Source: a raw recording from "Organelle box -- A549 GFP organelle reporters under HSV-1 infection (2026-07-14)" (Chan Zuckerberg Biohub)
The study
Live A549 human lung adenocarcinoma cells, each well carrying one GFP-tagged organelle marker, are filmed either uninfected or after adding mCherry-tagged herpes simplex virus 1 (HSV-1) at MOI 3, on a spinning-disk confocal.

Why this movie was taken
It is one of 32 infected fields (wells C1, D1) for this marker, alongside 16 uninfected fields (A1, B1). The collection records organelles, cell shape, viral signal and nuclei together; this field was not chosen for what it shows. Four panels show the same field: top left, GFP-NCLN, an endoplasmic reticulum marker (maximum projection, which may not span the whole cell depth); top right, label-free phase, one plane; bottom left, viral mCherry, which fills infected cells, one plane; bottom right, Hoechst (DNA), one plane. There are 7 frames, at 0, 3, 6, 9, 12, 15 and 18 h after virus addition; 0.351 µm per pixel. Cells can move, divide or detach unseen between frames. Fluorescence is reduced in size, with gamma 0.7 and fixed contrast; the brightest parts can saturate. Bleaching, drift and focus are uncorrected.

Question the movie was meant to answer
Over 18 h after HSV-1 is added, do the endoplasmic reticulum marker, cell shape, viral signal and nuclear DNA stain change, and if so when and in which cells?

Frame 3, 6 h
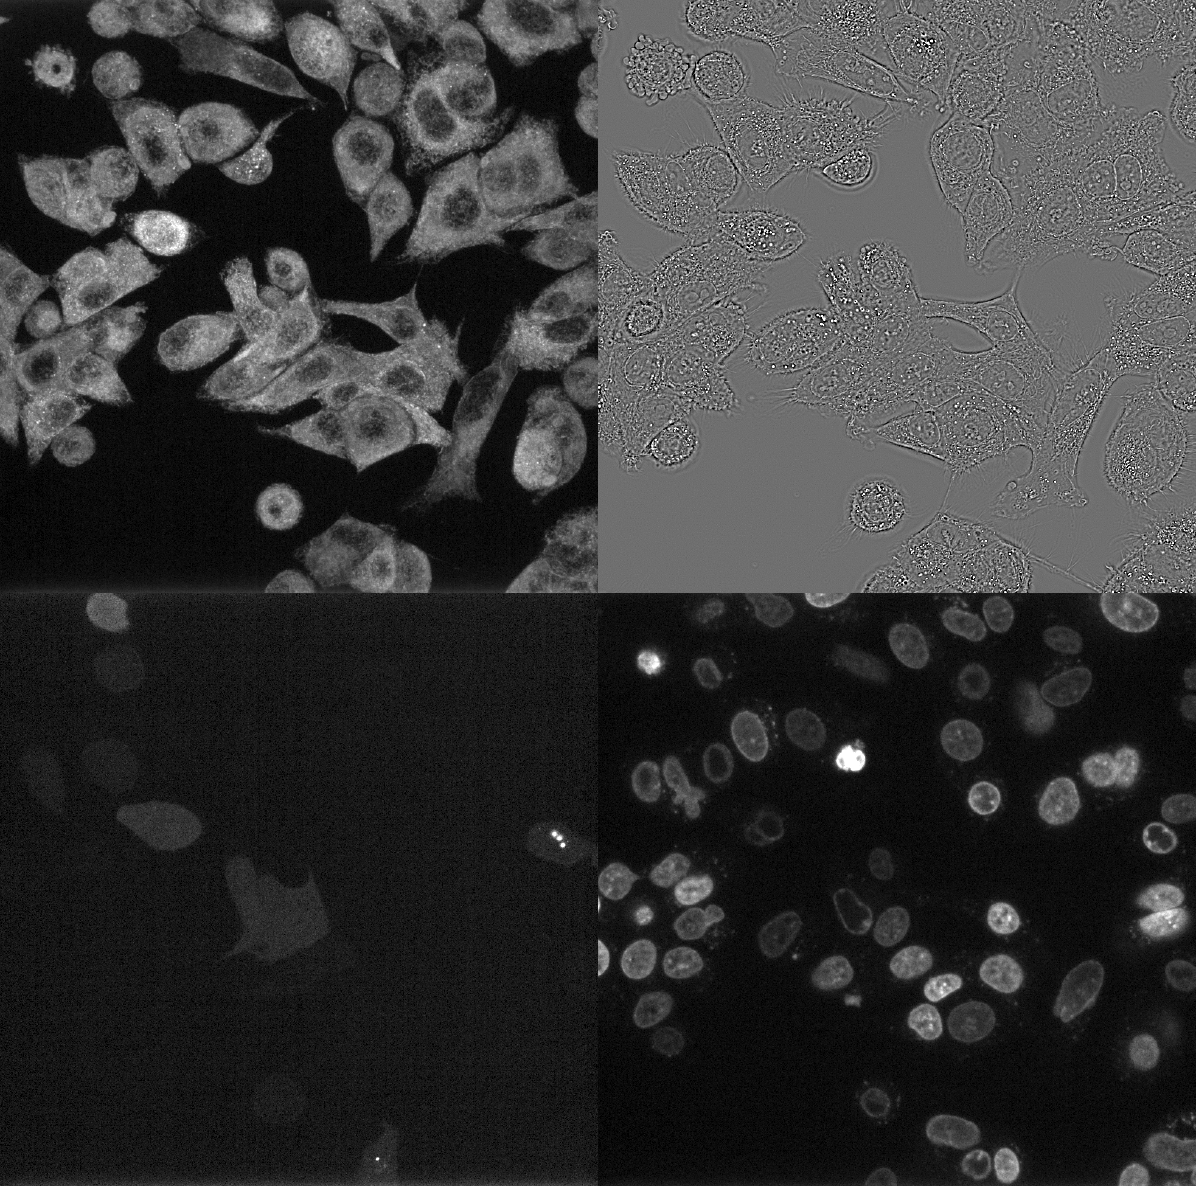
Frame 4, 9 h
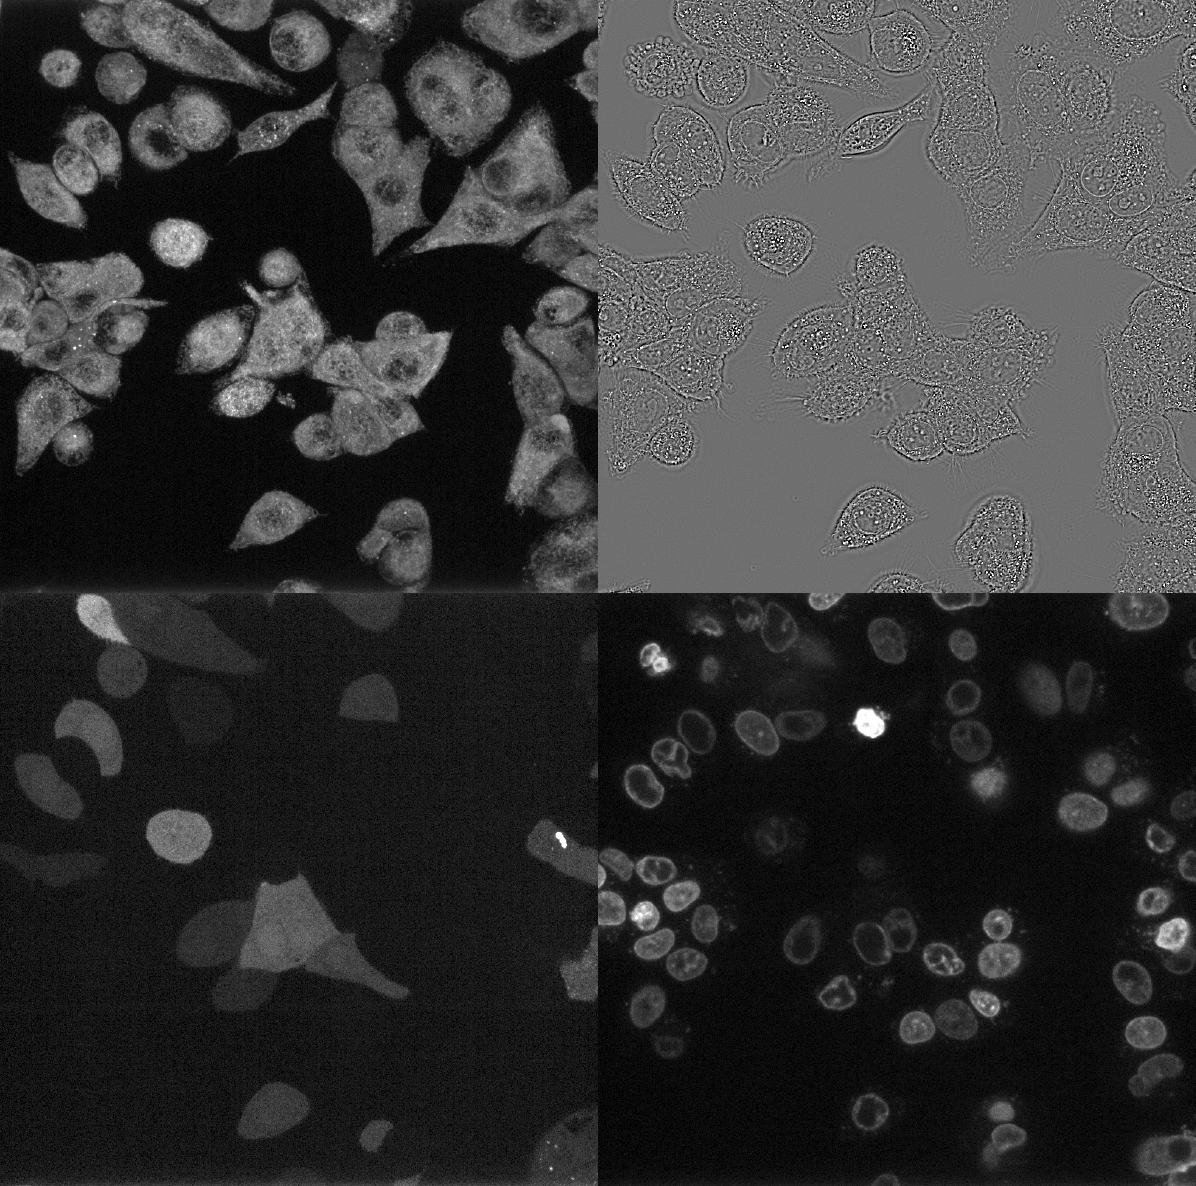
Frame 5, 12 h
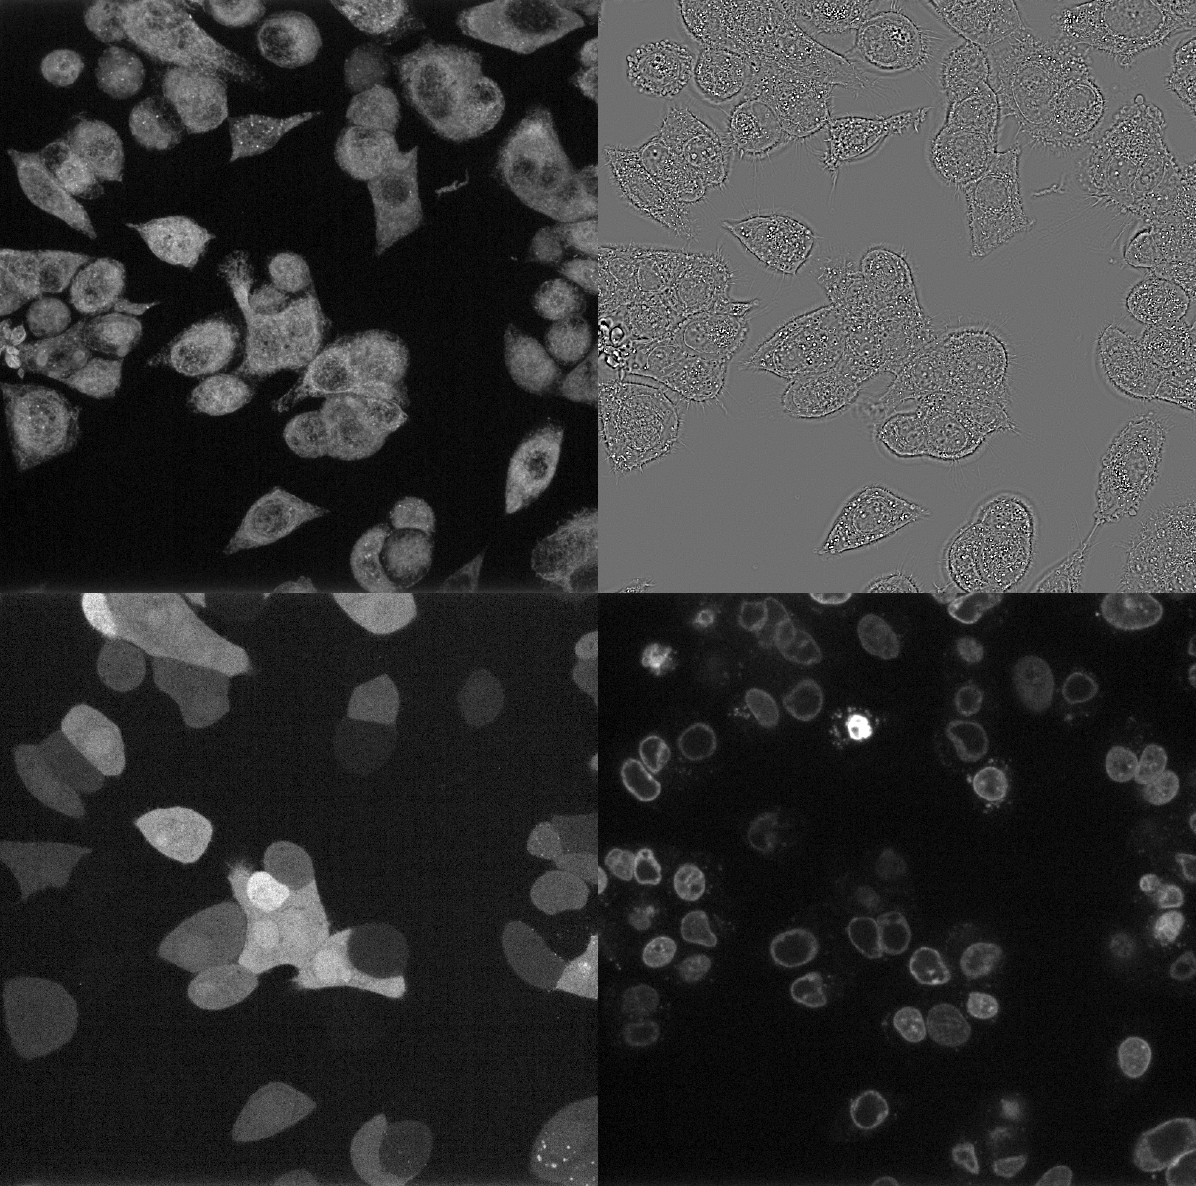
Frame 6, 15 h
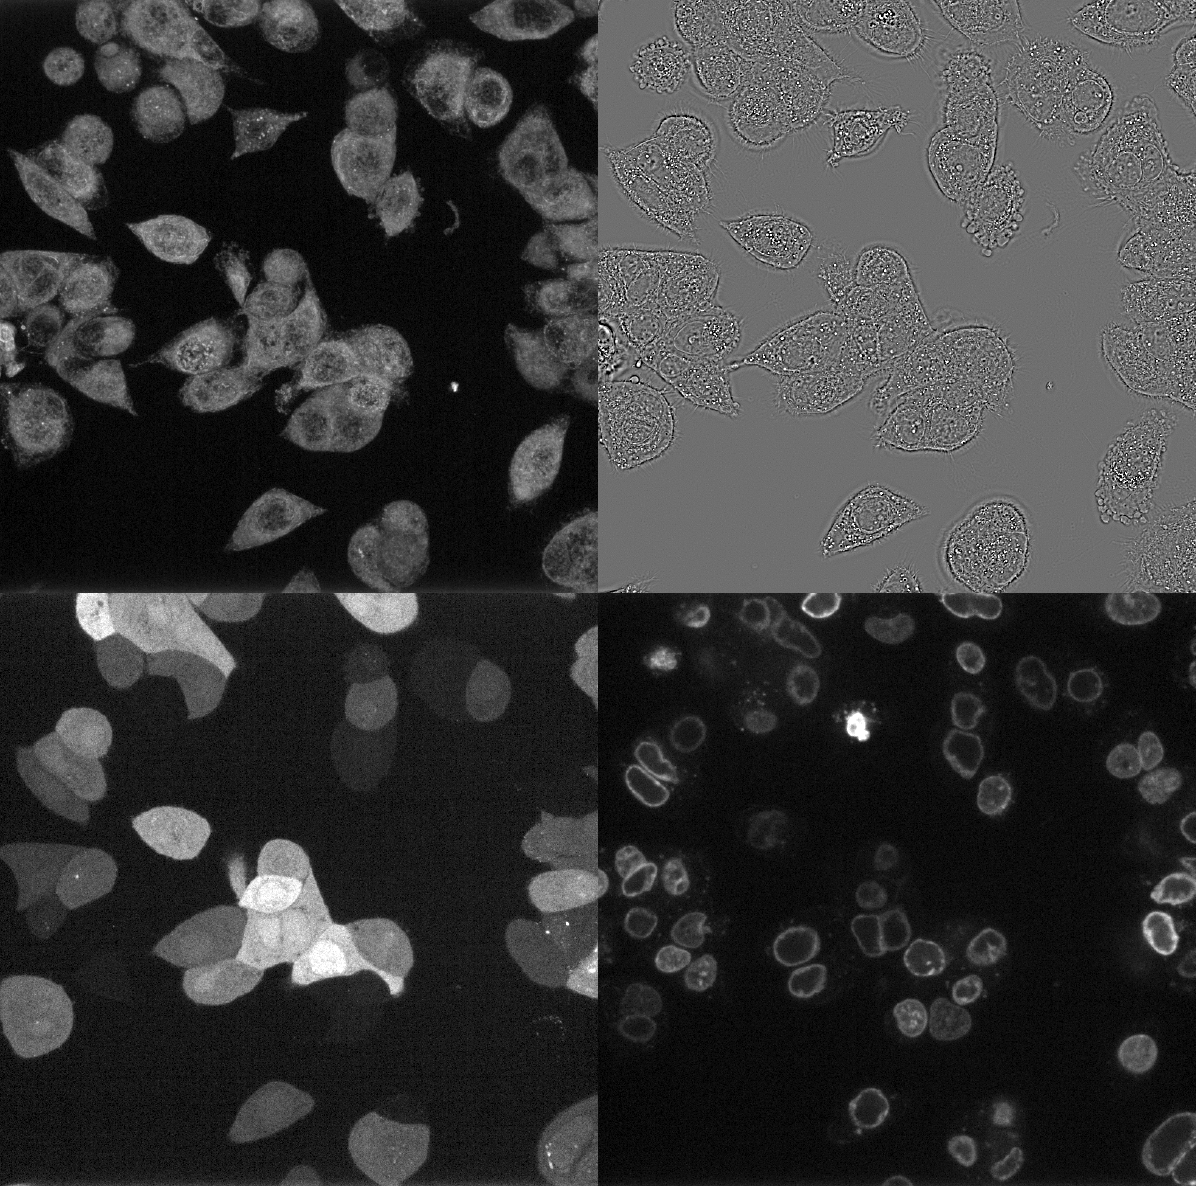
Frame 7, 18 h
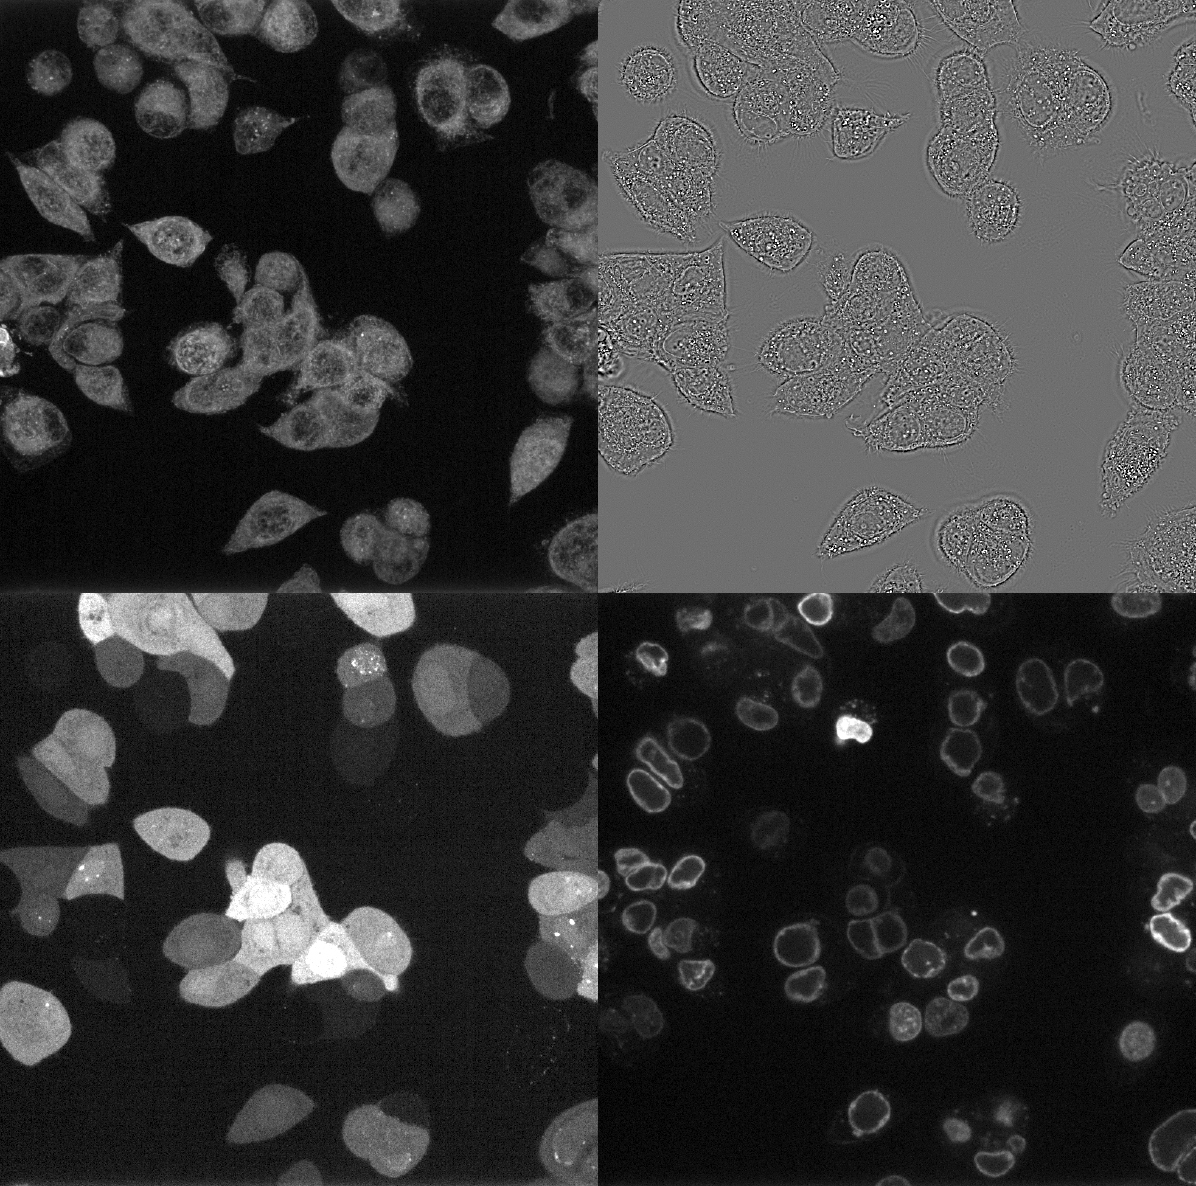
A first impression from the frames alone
Chromatin hollowing precedes and can uncouple from viral mCherry accumulation. Seen: the cupped cell has marginated chromatin at 9 h with mCherry at background and is positive at 12 h. The large upper-right cell hollows at 15 h while barely positive and brightens by 18 h. The lower chain cell is hollow from 12 h yet faint through 18 h. Known: replication compartments displace host chromatin. Inference: either the reporter is late or poorly expressed in some cells, or some infections replicate DNA but stall in late expression. The persistently faint hollow cell fits a stall better than a simple lag.

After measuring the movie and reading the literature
Few hollowed nuclei stay dim in viral red
In herpes-infected cells the host DNA is usually pushed to the rim of the nucleus in the same 3-hour step as, or after, the first detectable viral red signal; only 3 of 41 nuclei followed while hollow stayed very dim or dark for three frames (6 h).

The tests that would establish a stall (viral DNA and late-protein staining, an inhibitor, finer time steps) cannot be run on this archive, and the order test I could run came out against the finding's title.

During lytic HSV-1 infection, replication compartments push host chromatin to the nuclear rim. The first reader proposed that this hollowing precedes viral mCherry and can be uncoupled from it, favouring a stall before late expression.

The hollowing is real: 0 of 701 uninfected nucleus-frames exceed a rim-to-core ratio of 2.3, against 16-21 nuclei per infected field at the last frame.

The order is not as claimed. With cut-offs set from uninfected nuclei, hollow came first in 1 of 33 tracked nuclei, same frame in 16, mCherry first in 16; in sharply focused nuclei 0, 9 and 9. A stricter mCherry cut moves the balance, up to 13 of 43, so 'first' partly reflects how sensitive each readout is.

The named cells fit this. The lower chain cell goes from 1.5 to 3.8 to 6.4 (9, 12, 18 h) with mCherry 5, 31, 43: faint and flat, not negative. The large upper-right cell starts both in one interval, then brightens about tenfold. The cupped cell at 9 h is at mCherry background with a compartmented nucleus, but its index (1.29) is not a ring. The single hollow-first case is the middle chain cell at 6 h.

Uncoupling is seen, rarely: 3 of 41 tracks with three or more hollow frames end dim, one each in the main movie, D1_4 and C1_9, none in D1_12. The C1_9 nucleus is a sharp ring at cell-free mCherry background at 9, 12 and 15 h, and barely above it at 18 h. Faint hollow nuclei usually catch up (median 3.7-fold per interval; 2 of 21 flat). The reverse also occurs: 16 mCherry-positive nuclei were not hollow at the last frame, 7 of them sharp.

Could the processing make this? Hoechst and mCherry are single planes, not projections, so focus can blur rims and shift the order, but controls processed alike show no rings. Downsizing and 8-bit gamma limit precision near background; saturation affects only bright cells. Three-hour sampling hides most of the order.

Margination plus variable reporter timing and strength is the best explanation. The cause of the three dim cells is untested: weak, silenced or lost reporter, a stall, or, for the dark cell, ring-stage apoptosis. The record gives no promoter, so dim red is not evidence about late genes.

The nearest paper opened, PMC10901367, already reports lagging and stalled HSV-1 infections in single live cells; PMC6832731 gives margination kinetics. What is left is a small count of hollow nuclei that a reporter would miss.

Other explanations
1. Stall after genome replication, before late expression (first reader's preference). For: flat dim signal in 2 cells, dark in 1; stalled dual-reporter infections are published. Against: mCherry fills nucleus and cytoplasm, need not be a late protein; no early or late marker. About 30% for the 3 cells; not testable here.
2. Reporter weak, silenced or lost, or few genomes expressed. Fits all 3 cells; about 50%; not testable here.
3. Focal plane. Hoechst and mCherry are single planes. Against as cause of rings: 0 of 701 controls, sharp rims, rings lasting 2-4 frames. But focus does affect order: sharp-only filtering cuts tracks from 33 to 18, and some mCherry-first nuclei are blurred. About 5% for the named rings.
4. Ring-stage apoptosis, for the C1_9 dark cell. For: bright ring, condensed neighbour. Against: hollow 9-18 h, ER marker and outline retained. About 15% for that cell.
5. Maturation lag and detection limit. Enough for the single hollow-first nucleus. Bleaching does not fit, since neighbours brighten.
6. Spillover from bright neighbours. Raised the dark cell's whole-nucleus value to 21 against 2 in the core; core-only values used.

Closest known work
Nearest: PMC10901367 (opened, passages): dual-reporter HSV-1 (CMV-YFP; late mCherry-VP26) in single neurons and Vero cells; late signal follows early signal by about 6.4-6.6 h with weak correlation, and many 'stalled' cells never turn red. Same: lag and stall between stages in live single cells. Differs: no chromatin readout. Left as new: only that 3 of 41 tracked hollow nuclei were dim or dark in a reporter.
PMC6832731 (opened, passages): live Hoechst with EYFP-ICP4; compartment growth and margination concurrent, from about 4 hpi in Vero. Differs: followed through an immediate-early reporter.
PMC7948757 (opened, passages): ICP0-eYFP / gC-mCherry stages, wide spread at MOI 3; no per-cell hollowing against reporter in the passages read.
PMC6570482 (opened, passages): extreme variation in viral expression, abortive cells.
PMC10374626 (opened, passages): heterogeneous viral proteins and compartments, fixed cells.
PMC12153267 (opened, passages): late-protein threshold for progeny.
PMC5138200 (opened, passages): CMV-mCherry HSV-1; limited genomes expressed per cell.
PMC4234296 (abstract only): reporter silencing makes GFP an unreliable marker, in KSHV.

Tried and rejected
'Hollowing precedes mCherry' as a rule: rejected, 1 of 33 at control-set thresholds. An earlier count with looser cuts (HI 2, whole-nucleus mCherry 12) gave 4 hollow-first, 22 same, 10 mCherry-first of 36, but HI 2 lies inside the control range (5 of 701 above it). Focal plane as cause of rings: rejected. Whole-nucleus mCherry for dark cells: rejected for spillover. D1_12 (356,199), dim at 12 h, was bright by 15 h: a lag. D1_4 (138,380), 2-23-49: still rising. The reverse uncoupling also exists: at the last frame 16 nuclei with core mCherry>30 are not hollow (HI<=1.5), 7 of them in sharp focus. Not runnable: z-stacks, ICP8 or late-protein stain, polymerase inhibitor, finer time steps, all 32 fields. Tracking loses dim, touching or edge nuclei; the cupped cell merged with a neighbour at 18 h and was read by eye. My first draft's '16-24 hollow nuclei per field by the last frame' was wrong; it is 16-21.

